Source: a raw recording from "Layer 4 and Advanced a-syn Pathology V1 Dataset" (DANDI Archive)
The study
Alpha-synuclein preformed fibrils, which seed Lewy-like aggregates, were injected into mouse primary visual cortex (V1). Neuronal calcium was then imaged in vivo to follow layer 4 activity (Scnn1a-Cre:GCaMP8s mice, 3-6 months after injection) and activity at an advanced stage (Thy1-jRGECO1a mice, 11-13 months).

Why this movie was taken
It is one of many runs, with visual stimulation or spontaneous activity, collected to follow V1 activity. It shows live Thy1-jRGECO1a mouse 1167 at 11 months; whether it received fibrils or was a control is not stated. The run is labelled DG, read as drifting gratings; stimulus times are not stored. Two-photon imaging of jRGECO1a, a red calcium indicator in excitatory neurons, brighter when they fire; it does not label aggregates. Left: fluorescence, fixed contrast. Right: rise above each pixel's 30th percentile in this clip, same field, 0% (black) to +44% (white); fine speckle is noise, embossed edges are tissue motion. The clip is a 59.6 s excerpt (raw frames 247-846 of 1500, 10 per second), 4 averaged per frame, 0.4 s apart, rigidly aligned and smoothed in time and space, so brief or weak events may be blurred. Bleaching is not corrected. Scale not recorded; orientation may be rotated or mirrored.

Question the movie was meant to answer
Does fluorescence change in this field during the run, and if so where, when and how often? It may be uneventful.

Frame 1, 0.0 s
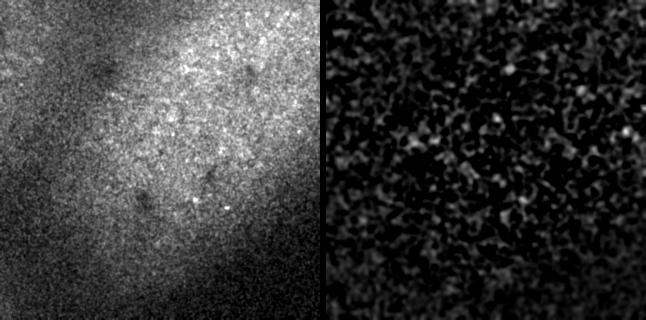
Excitatory neurons in the visual cortex of this 11-month-old mouse carry jRGECO1a, a calmodulin-based sensor that brightens when spikes open voltage-gated channels and calcium enters the cell. In other Thy1-jRGECO1a mice the signal halves within about 0.11-0.18 s of the last response peak (PMC6181368), so a single brief burst should mark only two or three of these smoothed 0.4 s frames; longer rises would need continued firing, or movement. In healthy V1, drifting gratings drive subsets of neurons tuned to orientation and direction, so responses are usually scattered and recurrent. The study asks how that activity fares once synuclein aggregates are advanced, but this animal's treatment is unstated and aggregates are unlabelled.

Here the indicator fills mostly a fine-grained neuropil of dendrites and axons, with few cell bodies I can outline. The small bright points are probably processes cut in cross-section, indicator stored in lysosomes, as reported in these mouse lines (PMC6181368), or autofluorescent lipofuscin. The small dark patches could be vessels or unlabelled somata, and the broad dim flanks may lie under surface vessels or out of the focal plane.

At this moment the network looks quiet: no cell-shaped or field-wide calcium rise stands out. A few compact spots in the brighter neuropil exceed the speckle, perhaps small active processes, but one frame cannot separate them from noise.

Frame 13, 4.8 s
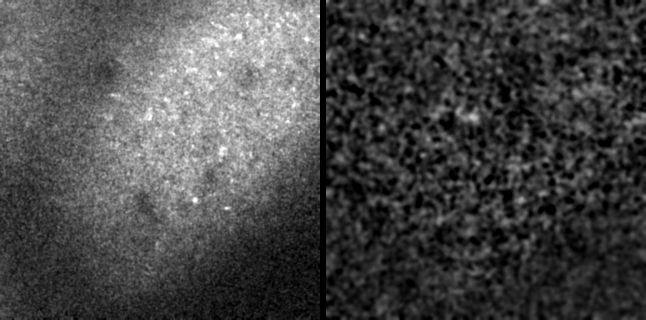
A sparse set of neuronal elements becomes active here, then recovers. Between 1.6 and 2.4 s, two compact spots in the bright neuropil light up together, along with at least one in the dim flank opposite. The strongest holds a nearly level rise from 2.4 to 3.6 s, is faint by 4.0 s and gone by 4.8 s. Because this sensor recovers within a fraction of a second, so long a plateau fits repeated spiking better than one burst followed by slow clearance. The same spot was weakly raised at 0.0 s, so it was perhaps active then too.

The two neighbours could be branches of one cell or separate small profiles; the distant partner suggests shared drive, perhaps a grating. A brief focus shift could also bring spots into view.

By 4.8 s a weak, diffuse rise covers the field, including the dim corner where almost no tissue is visible. A similar step passed at about 0.4-1.2 s. Light added equally everywhere, probably stray light tied to the visual stimulus, explains this better than neuropil firing or tissue movement.

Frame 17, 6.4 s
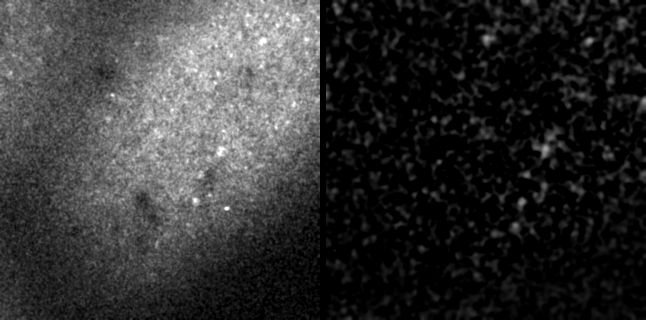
Another handful of small neuronal profiles brightens while the added light passes. By 5.2 s three separate spots in the bright neuropil rise together. The middle one, beside the upper dark patch, builds to 5.6 s, weakens at 6.0 s and is gone by 6.4 s, a course that fits a short spike burst. The uppermost and the lowest sit on persistent bright points, and their rises are small beside the contrast those points already have, so firing there is doubtful. A stronger rise at another persistent bright profile emerges from 5.6 s and remains at 6.4 s.

Meanwhile the diffuse signal collapses across the whole field. Much of this is the extra light switching off, because the dim corner falls with everything else. Beyond it, the neuropil of the band was itself raised by about 6% at 5.2-5.6 s and returns by 6.4 s, which could be a brief shared calcium rise or a small change in depth. Added light brings extra noise and lowers contrast, so the apparent sharpening of points and patches afterwards is weak evidence for movement.

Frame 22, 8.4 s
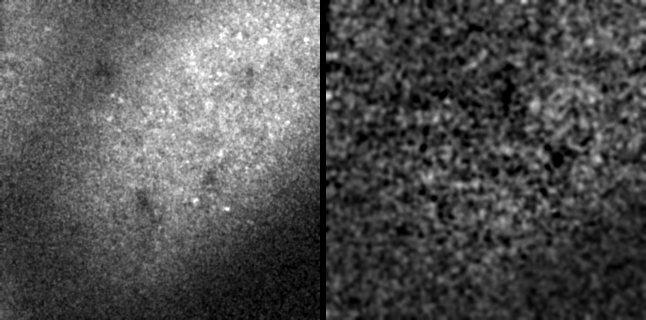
The neuropil stays quiet until about 7.6 s, then brightens across almost the whole field by 8.4 s, from two overlapping sources. One is the added light, which returns four seconds after the last step and lifts even the dim corner; a beat that regular suits a stimulus cycle, not an animal shifting posture. The other is a rise of about 6% in the neuropil of the band beyond that light by 8.4 s, which may be calcium entering many dendrites and axons at once, from a grating or arousal, or a small change in depth. The rise is patchy, strongest in the brighter neuropil, where one compact spot emerges at 8.0 s and persists.

Before this, the profile that began brightening at 5.6 s stays raised through 7.2 s and fades by 7.6 s. That is about 1.6 s, long for this sensor, so it implies continued firing or slow refocusing of its bright point. Near the far edge, another small profile peaks at 6.8-7.2 s and dims by 8.0 s, while the surrounding neuropil stays quiet until the end; that makes a local spike burst plausible.

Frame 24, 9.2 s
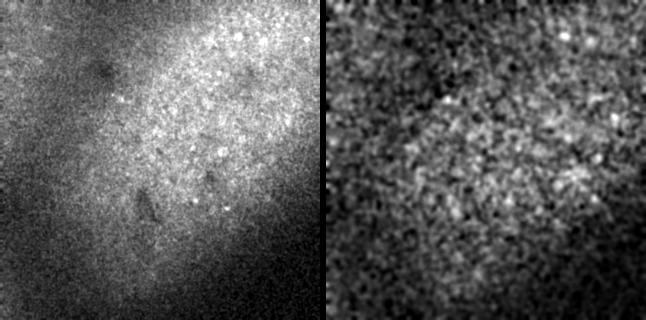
The neuropil rise keeps building, from about 6% above its usual level at 8.4 s to 14% at 9.2 s, while the added light is already fading from the dim corner. It therefore outlasts that light and belongs to the tissue. The band and the dim flank opposite gain by a similar fraction. Broad synaptic drive, perhaps from a grating or arousal, could load calcium into many processes at once, and growth over 0.8 s in a sensor this fast would need spiking that continues. A change in depth or in tissue optics could also brighten everything in proportion, so widespread firing is plausible but unproven.

Several compact profiles stand out by 9.2 s. One near the upper edge brightens late, on an already bright point. Another, where the band meets the dim flank, is up by 8.8 s but has dark patches beside it, which suggests displacement. A loose cluster near the opposite margin is raised at both times, making it a better candidate for local firing. The compact spot from 8.0 s has faded into its surroundings.

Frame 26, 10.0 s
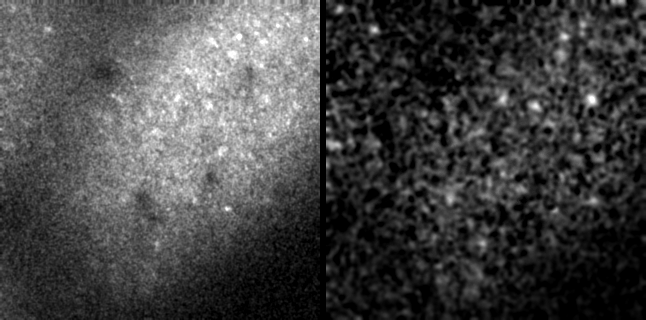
The broad neuropil rise now subsides across the field, from about 13% above its usual level at 9.6 s to 7% at 10.0 s. No added light is present in this interval, since the dim corner is back at its dark level, so the fall belongs to the tissue: calcium leaving dendrites and axons as shared drive stops, or a change in depth. A persistent bright point at the band's lower edge has lost about a third of its contrast since 8.0 s, although its bright neighbour loses less. That suggests a small focal shift is beginning and could share in the decline. The loose cluster I favoured as local firing breaks up by 9.6 s along with its surroundings, so it no longer stands apart.

Against this decline, three compact neuronal profiles brighten in the band: two by 9.6 s, holding position and remaining up at 10.0 s, and a third only at 10.0 s. The first two are the better candidates for spike bursts. All three coincide with bright points at 10.0 s, so refocusing could add to them. The upper-edge profile fades after 9.6 s.

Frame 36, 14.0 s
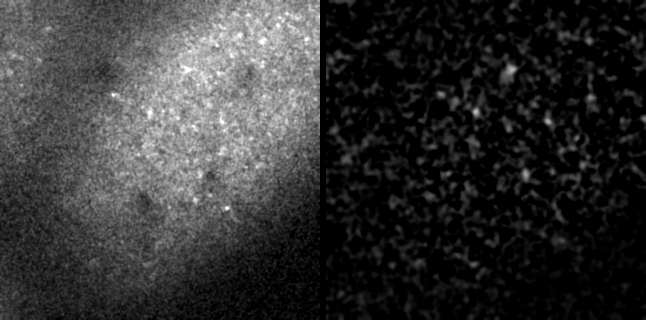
The strongest local event of this interval comes from a profile below the upper dark patch, plausibly a spike burst. It is up at 11.2 s, peaks at 11.6 s at about 40% above its surroundings' change, is still high at 12.0 s and much weaker by 12.4 s. It lies close to the profile nearest the band's far side at 10.0 s, but not on it, so it is a separate process; it occupies the same place as the spot that flared at 5.6 s. A second profile in the mid-band brightens twice, high at 10.0 s, weaker at 10.8 s and high again at 12.0 s, before it is lost by 12.8 s.

The neuropil then rises diffusely by 12.8 s, with two profiles in the dim flank. One persists to 13.2 s, when two others appear at the band's lower edge. By 14.0 s the diffuse signal collapses. Much of this rise and fall is added light, present in the dim corner and again four seconds after the previous step. The persistent lower-edge point falls to about a third of its earlier contrast at 12.4 s while its neighbour holds, so a modest focal shift probably continues through these bursts.

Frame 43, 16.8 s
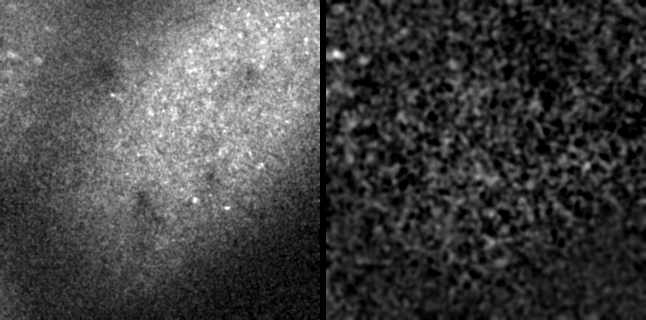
One small neuronal profile in the upper band gives the strongest isolated rise of this interval, plausibly a spike burst with sustained calcium entry. It is weakly up at 14.0 s, grows to about 14.8 s, remains strong at 15.2 s and is gone by 16.0 s. It brightens while the surrounding neuropil stays low, and in the same place as the spot that was raised from 2.0 to 3.6 s, so it is probably one process that becomes active intermittently. Focus could still contribute.

A profile in the far dim flank rises by 15.2 s, peaks at 15.6-16.0 s and is still raised at 16.8 s, while one near the opposite margin stands out at 16.0 s and fades sooner. Such staggered, local events resemble sparse firing more than shared drive.

From 16.4 s a diffuse rise spreads even into the dim corner. It comes four seconds after the last such step and adds light about equally to dim and bright tissue, so stray light tied to the stimulus explains it better than refocusing. The neuropil hardly rises beyond it.

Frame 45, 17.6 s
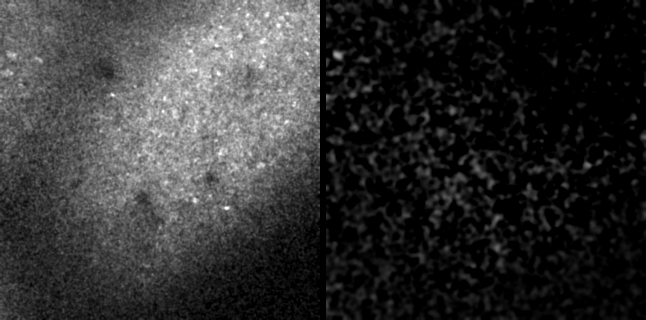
The added light switches off again, so the diffuse rise leaves nearly the whole field by 17.6 s, the dim corner included. The neuropil then falls a further 4% below its usual level at 17.6 s, starting in the upper part of the band, with a weak remainder toward the lower band. This extra loss belongs to the tissue: shared activity may be lower than usual, or the plane may have shifted slightly with a tilt. The more compact look of the dark patches does not settle it, because contrast recovers when background light is removed.

Against this fall, the profile in the far dim flank stays raised, although it has been declining steadily since 16.4 s and has lost well over half of its rise by 17.6 s. Elevated since 15.2 s, it outlasts what a single brief burst should give in this fast sensor, so repeated spiking that dies away is the better reading, although its bright point also persists. At the band's lower edge, a persistent bright point strengthens at 16.8-17.2 s and then weakens, which looks more like focus than firing. Two other profiles stand out only at 17.2 s and may be noise.

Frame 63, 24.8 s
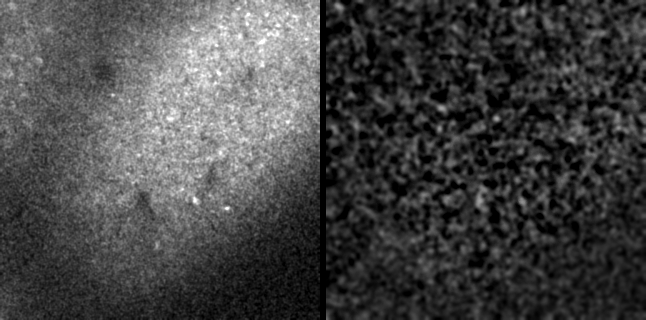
A few small neuronal profiles brighten again and again, which fits intermittent spike bursts. One, where the band meets the dim flank, is up at 18.8 s, strongest at 20.0 s, lost by 21.2 s and weakly back at 22.4 s in the same place. Two mid-band profiles stand out together at 23.6 s, possibly sharing input. They do so while the surrounding neuropil is near its usual level, having recovered from a low of about 8% below it at 18.0 s.

The bright point at the band's lower edge does something different. It regains its contrast between 18.0 and 19.6 s and then stays bright, varying by only about a tenth around that level, to 24.8 s. It seems strong against a baseline that includes its earlier dim period, but its own fluctuations are little larger than those of its steady neighbour. It therefore looks like a structure returned to focus, perhaps a lysosome or other inert inclusion, and not a process firing repeatedly.

By 24.8 s the rise is field-wide and reaches even the dim corner, as one at 20.4 s did. The four-second spacing again points to stimulus-linked background light.

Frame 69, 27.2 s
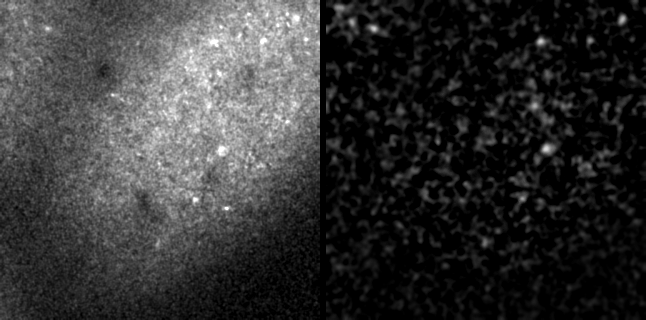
Several small neuronal profiles become active in sequence here, giving a clear run of probable spike bursts. One in the upper band emerges at 25.2 s, stays strong from 25.6 to 26.4 s and is faint by 27.2 s. A second, just below it, lights up abruptly at 25.6 s and is lost by 26.8 s; it is the site beside the upper dark patch that also flared at 5.6 and 11.6 s. A third, farther down the band, is weak at 26.0 s and bright at 26.4-26.8 s, and it keeps most of its rise at 27.2 s. Staggered onsets suggest separate cells or processes rather than one shared volley.

The third flares from a faint existing point while two steady bright points nearby barely change, which favours firing over a focus shift. Since this sensor recovers within a fraction of a second, its slow loss implies firing that continues. Short extensions beside it at 26.4 s could be dendrite.

Meanwhile the field-wide rise drains from 25.6 s. Part is the added light going off, also visible in the dim corner, and part is a neuropil rise of about 5% at 25.2-25.6 s that returns to its usual level by 26.4 s.

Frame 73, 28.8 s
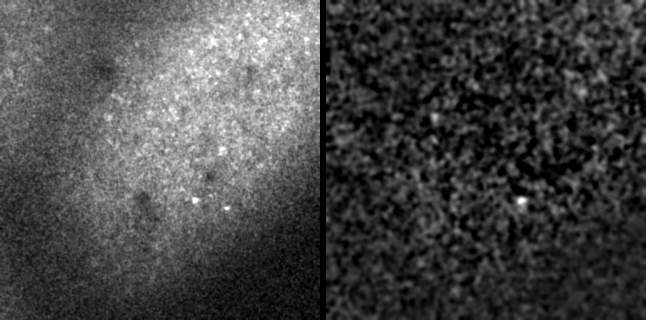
Two small neuronal profiles near the upper edge brighten together, compatible with spike bursts under shared drive. They strengthen from 27.2 to 27.6 s, stay high at 28.0 s and fade at 28.4 s. The one at the band's upper corner lies where a profile peaked at 6.8-7.2 s, so the same process has probably been active twice. A profile in the far flank rises with them at 27.6 s. The profile farther down the band, my best firing candidate, declines only gradually, to about half its rise by 28.4 s, and does not disappear; it merely stands out less once the surroundings brighten. Such persistence needs continued firing, or a bright point held in focus, since the sensor itself recovers faster.

The persistent bright point at the band's lower edge seems to flare at 28.4-28.8 s, but its own contrast grows by only about a tenth, within its usual fluctuation, so I would not call this a burst. From 28.4 s a weak rise spreads into the dim corner, four seconds after the last, and the neuropil does not rise beyond it. Stimulus-linked light is the likely cause.

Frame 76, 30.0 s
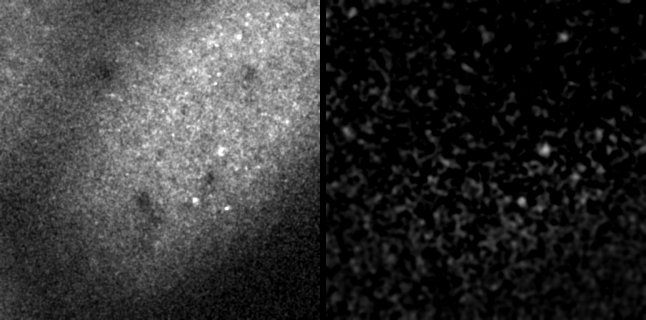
The mid-band profile that fired at 26.4 s strengthens again, while no new process is needed to explain the rest. It had kept roughly half of its earlier rise, grows from 29.6 s and is brighter at 30.0 s against falling surroundings. It is the same profile in the same place, so renewed spiking in one process is the simplest reading, although it sits on a persistent bright point that refocusing could also strengthen. A weaker spot near the upper edge stands out at 30.0 s, likewise on a persistent point, and is uncertain.

The bright point at the band's lower edge stays bright through this interval, changing by about a tenth. It only seems to wind down because the field around it, and the added light on top of it, decline. There is no transient here to assign to calcium.

The added light goes off as the dim corner darkens. The neuropil then falls about 5% below its usual level by 30.0 s, most clearly in the upper band, as it did near 17.6-18.0 s. Reduced shared activity or a slight tilt through the focal plane could both produce this.

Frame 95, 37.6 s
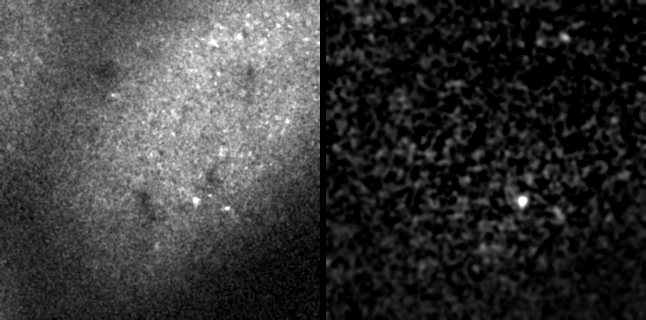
Two profiles fire almost together at 31.6-32.4 s, the strongest local rises of this interval. One, at the band's upper corner, peaks at 32.0 s and was last active at 27.6-28.0 s. The other, beside the upper dark patch, is high from 31.6 to 32.8 s and absent by 33.6 s; it is the site that flared at 5.6, 11.6 and 25.6-26.4 s. Repeated returns from exactly the same places fit individual processes bursting intermittently, and the near-coincidence hints at shared input, although a revisited focal depth could contribute.

The bright point at the band's lower edge seems to flare at 35.2 and 37.6 s. It is bright throughout, however, dipping near 32.8 and 36.4 s and recovering, by about a fifth of its contrast at most, and its neighbour fluctuates nearly as much. These changes are not convincing calcium transients. The mid-band profile is weakly up at 35.2 s. The upper-edge spot from 30.0 s returns to the same place at 37.6 s, so it is a real structure, whether active or refocused.

Weak field-wide steps at about 32.4 and 36.8 s reach the dim corner and keep the four-second beat of stimulus-linked light. The neuropil shows no sustained volley.

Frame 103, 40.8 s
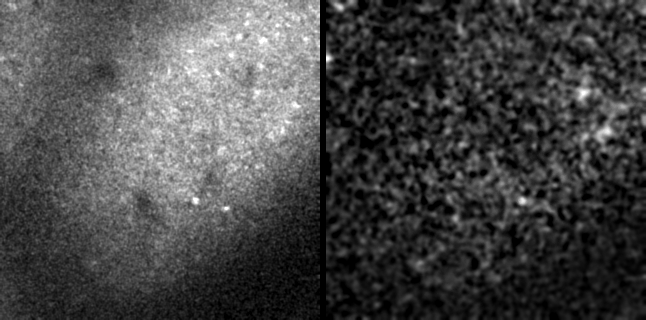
The clearest activity here is a profile at the band's upper corner, plausibly firing in a sustained burst. It is bright from 38.8 to 39.6 s, peaking at 39.2 s, while its surroundings are near their lowest, and it is nearly gone at 40.0 s. It occupies the same place as the profile active at 27.6-28.0 and 32.0 s, so one process probably bursts every several seconds. Two other upper-band spots stand out briefly at 38.4 s.

The lower-edge point, in contrast, changes little. Its contrast holds from 37.6 to 38.8 s and drops by less than a fifth by 40.0 s. The apparent burst and clearance come largely from comparison with a baseline that includes its earlier dim periods, as the surrounding neuropil also dims, so I would not count this as a calcium transient. A spot where the band meets the dim flank is raised only at 39.6 s and is uncertain.

The diffuse rise from 40.4 s reaches the dim corner, again on the four-second beat, but by 40.8 s the neuropil of the band also stands about 5% above its usual level. Two patches on the band's far side exceed it, possibly through local activity.

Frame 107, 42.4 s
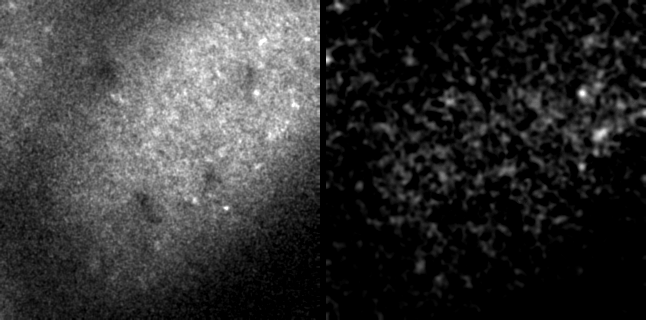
A group of neuronal profiles along the band's far side stays active, plausibly through a sustained burst that loads calcium into neighbouring neurites. The lower of the two patches from 40.8 s intensifies at 41.2 s with another spot beside it, stays strong at 41.6 s, then weakens but remains visible at 42.4 s. Their grouping could mean branches of one cell or shared input. The upper patch condenses into a compact spot and stays high while the neuropil falls. It is the site beside the upper dark patch that has flared repeatedly since 5.6 s, which favours an intermittently active process, though refocusing could contribute.

The lower-edge point starts to fade at 42.0 s and has lost almost a third of its contrast by 42.4 s, while its bright neighbour does not dim. It was steady for more than twenty seconds before, so this is probably the start of a small focal shift and not the end of a burst.

The added light leaves the dim corner first. The neuropil stays about 7% above its usual level at 41.2-41.6 s and then declines by 42.4 s, so a broad tissue rise outlasts that light here.

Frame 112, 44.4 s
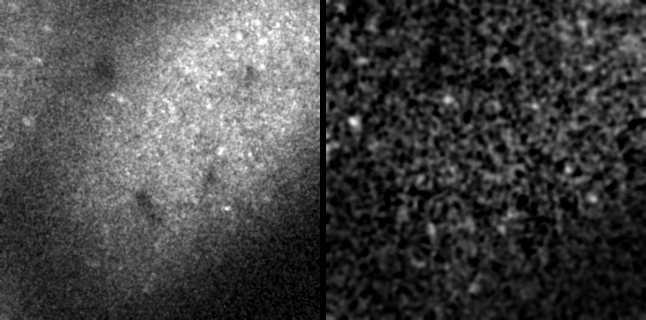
Two separate neuronal profiles now brighten almost together, compatible with spike bursts under shared drive. One lies in the mid-band and the other in the far dim flank. Both are weak at 42.8 s and strong at 43.2 s. The mid-band profile holds to 43.6 s, then fades to a trace by 44.4 s. The flank profile stays high throughout, long for this fast sensor, which would need continued firing. It lies where a flank spot was raised at 2.0-3.2 and 12.4 s, so it is a recurrent site.

Refocusing competes, because the plane really does seem to shift here. The lower-edge bright point falls to about a third of its former contrast by 43.2 s and stays there, and its neighbour dims too. The far-side group winds down meanwhile: its lower patch breaks up by 43.2 s, and the upper spot splits into two neighbours as it fades.

From 43.2 s the neuropil rises to about 5-7% above its usual level, before the added light returns to the dim corner at 44.0-44.4 s. The broad rise is thus partly in the tissue, through shared activity or the change of depth, and partly stimulus-linked light.

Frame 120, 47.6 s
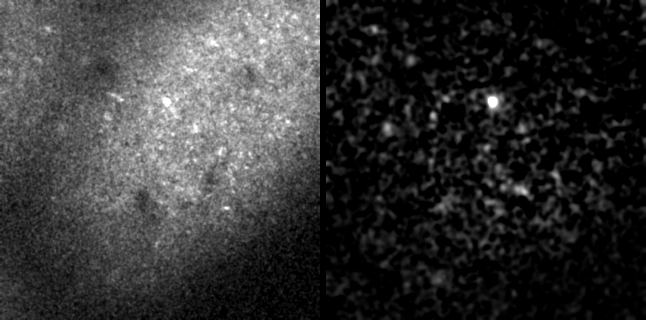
A profile on the band's side nearer the dim flank gives one of the strongest isolated rises so far, plausibly sustained spiking in a cell or thick process. It is not distinct at 46.4 s, emerges at 46.8 s, is bright by 47.2 s and still growing at 47.6 s while the surrounding neuropil falls. It lies where the partner of the upper-band spot lit up at 2.0-3.2 s, so this process is not new. A fine tail beside it in the fluorescence may be neurite. The lower-edge bright point remains faint, so the shifted focal plane could have strengthened it.

Earlier, several profiles in the upper and far-side band light up by 45.6 s, compatible with shared drive. Among them is the recurrent site beside the upper dark patch, high from 46.0 to 47.2 s. One dims by 46.0 s just as another brightens on a persistent point; most others hold to 46.4 s and are faint by 47.2 s. This staggering suggests separate bursts.

The flank profile vanishes by 44.8 s with its bright point, which weakens my suggestion of continued firing. The added light peaks at about 44.8 s, but the neuropil remains about 6-7% above its usual level until 46.8 s, so that part is in the tissue.

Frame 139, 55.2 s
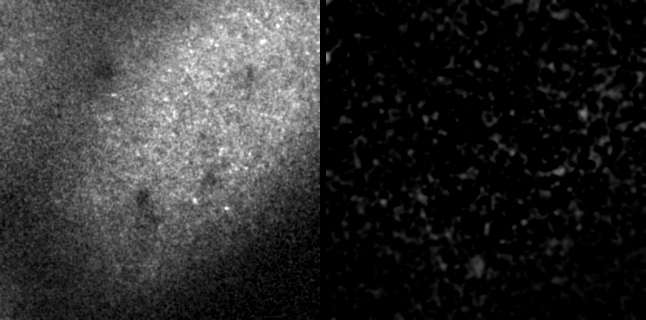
The profile that flared by 47.6 s stays high until about 49.6 s, far longer than one brief burst should last in this sensor, so repeated firing is the likelier cause, unless the shifted focus holds it in view. It is weaker at 50.0 s and nearly lost by 51.2 s. It then brightens again locally by 52.0 s, standing out from its own surroundings, so the diffuse rise does not explain that return.

Other neuronal profiles brighten in relay. One in the mid-band and one in the far dim flank peak at about 48.0-48.4 s, and both lose their prominence by 50.0 s. A different far-side profile is up at 50.0 and 51.2 s, with a close pair higher in the band. The recurrent profile at the band's upper corner is strong from 50.4 s and persists, more weakly, to 52.4 s. Shared drive is plausible for some of these.

The diffuse rises at about 48.8 and 52.4-52.8 s reach the dim corner and keep the four-second beat of stimulus-linked light. After the second, the neuropil drops to about 8-9% below its usual level at 54.0 s, a real tissue change, through less activity or a shift in depth. It recovers only partly by 55.2 s, with no convincing burst.

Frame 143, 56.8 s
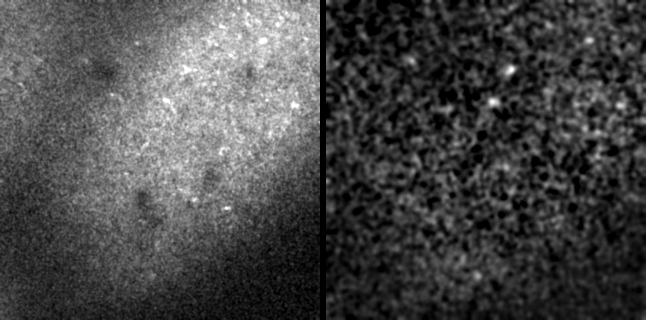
Two neighbouring neuronal profiles in the upper band brighten together, plausibly through spike bursts under shared drive or as two parts of one active cell. Neither stands out at 55.6 s. Both are up by 56.0 s while the surrounding neuropil is still low, strongest at 56.4 s, and each has lost around a third to a half of its local rise by 56.8 s, although the brighter surroundings then make them look high. These are the same two sites that lit up together at 2.0-3.2 s. Recurrence as a pair strengthens the case for common input or one cell, though a return to the same depth could also do it. The lower one has a short curved tail in the fluorescence by 56.8 s, probably neurite.

A far-side profile is raised at 56.0-56.4 s, then is lost among its surroundings by 56.8 s; a brief burst is possible but uncertain. The diffuse rise begins at 56.4 s and reaches the dim corner by 56.8 s, on the same four-second beat. Stimulus-linked light explains that part, while the neuropil of the band adds about 4% of its own by 56.8 s.

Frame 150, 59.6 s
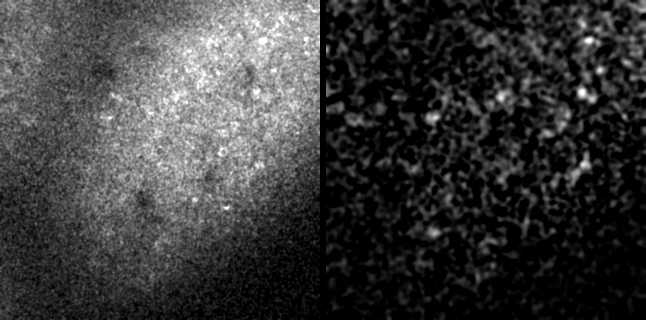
The sparse pattern continues to the end of the clip. The upper-band pair separates, one gone by 57.2 s and the other weak, then strong again at 57.6-58.0 s, which weakens my idea that they were two parts of one cell. An upper-edge spot is bright with it at 57.6 s and lost by 58.4 s, a plausible short burst. The lower-edge bright point also returns, regaining its full contrast by 57.6 s after some fourteen seconds of mostly faint signal, then weakening again from 58.8 s; a moving focal plane explains this better than firing.

A close pair beside the upper dark patch is then bright from 58.4 to 59.2 s and only slightly weaker at 59.6 s, compatible with sustained firing in neighbouring processes. The brighter of them is the site that has flared repeatedly since 5.6 s. A profile where the band meets the dim flank peaks at 58.8 s and declines over the next 0.8 s, at the place active at 20.0 s.

Overall, this minute shows recurrent, scattered local rises over slower, modest neuropil swings. A background light step every four seconds probably marks the stimulus cycle, but local rises show no clear lock to it, and nothing here reports pathology.

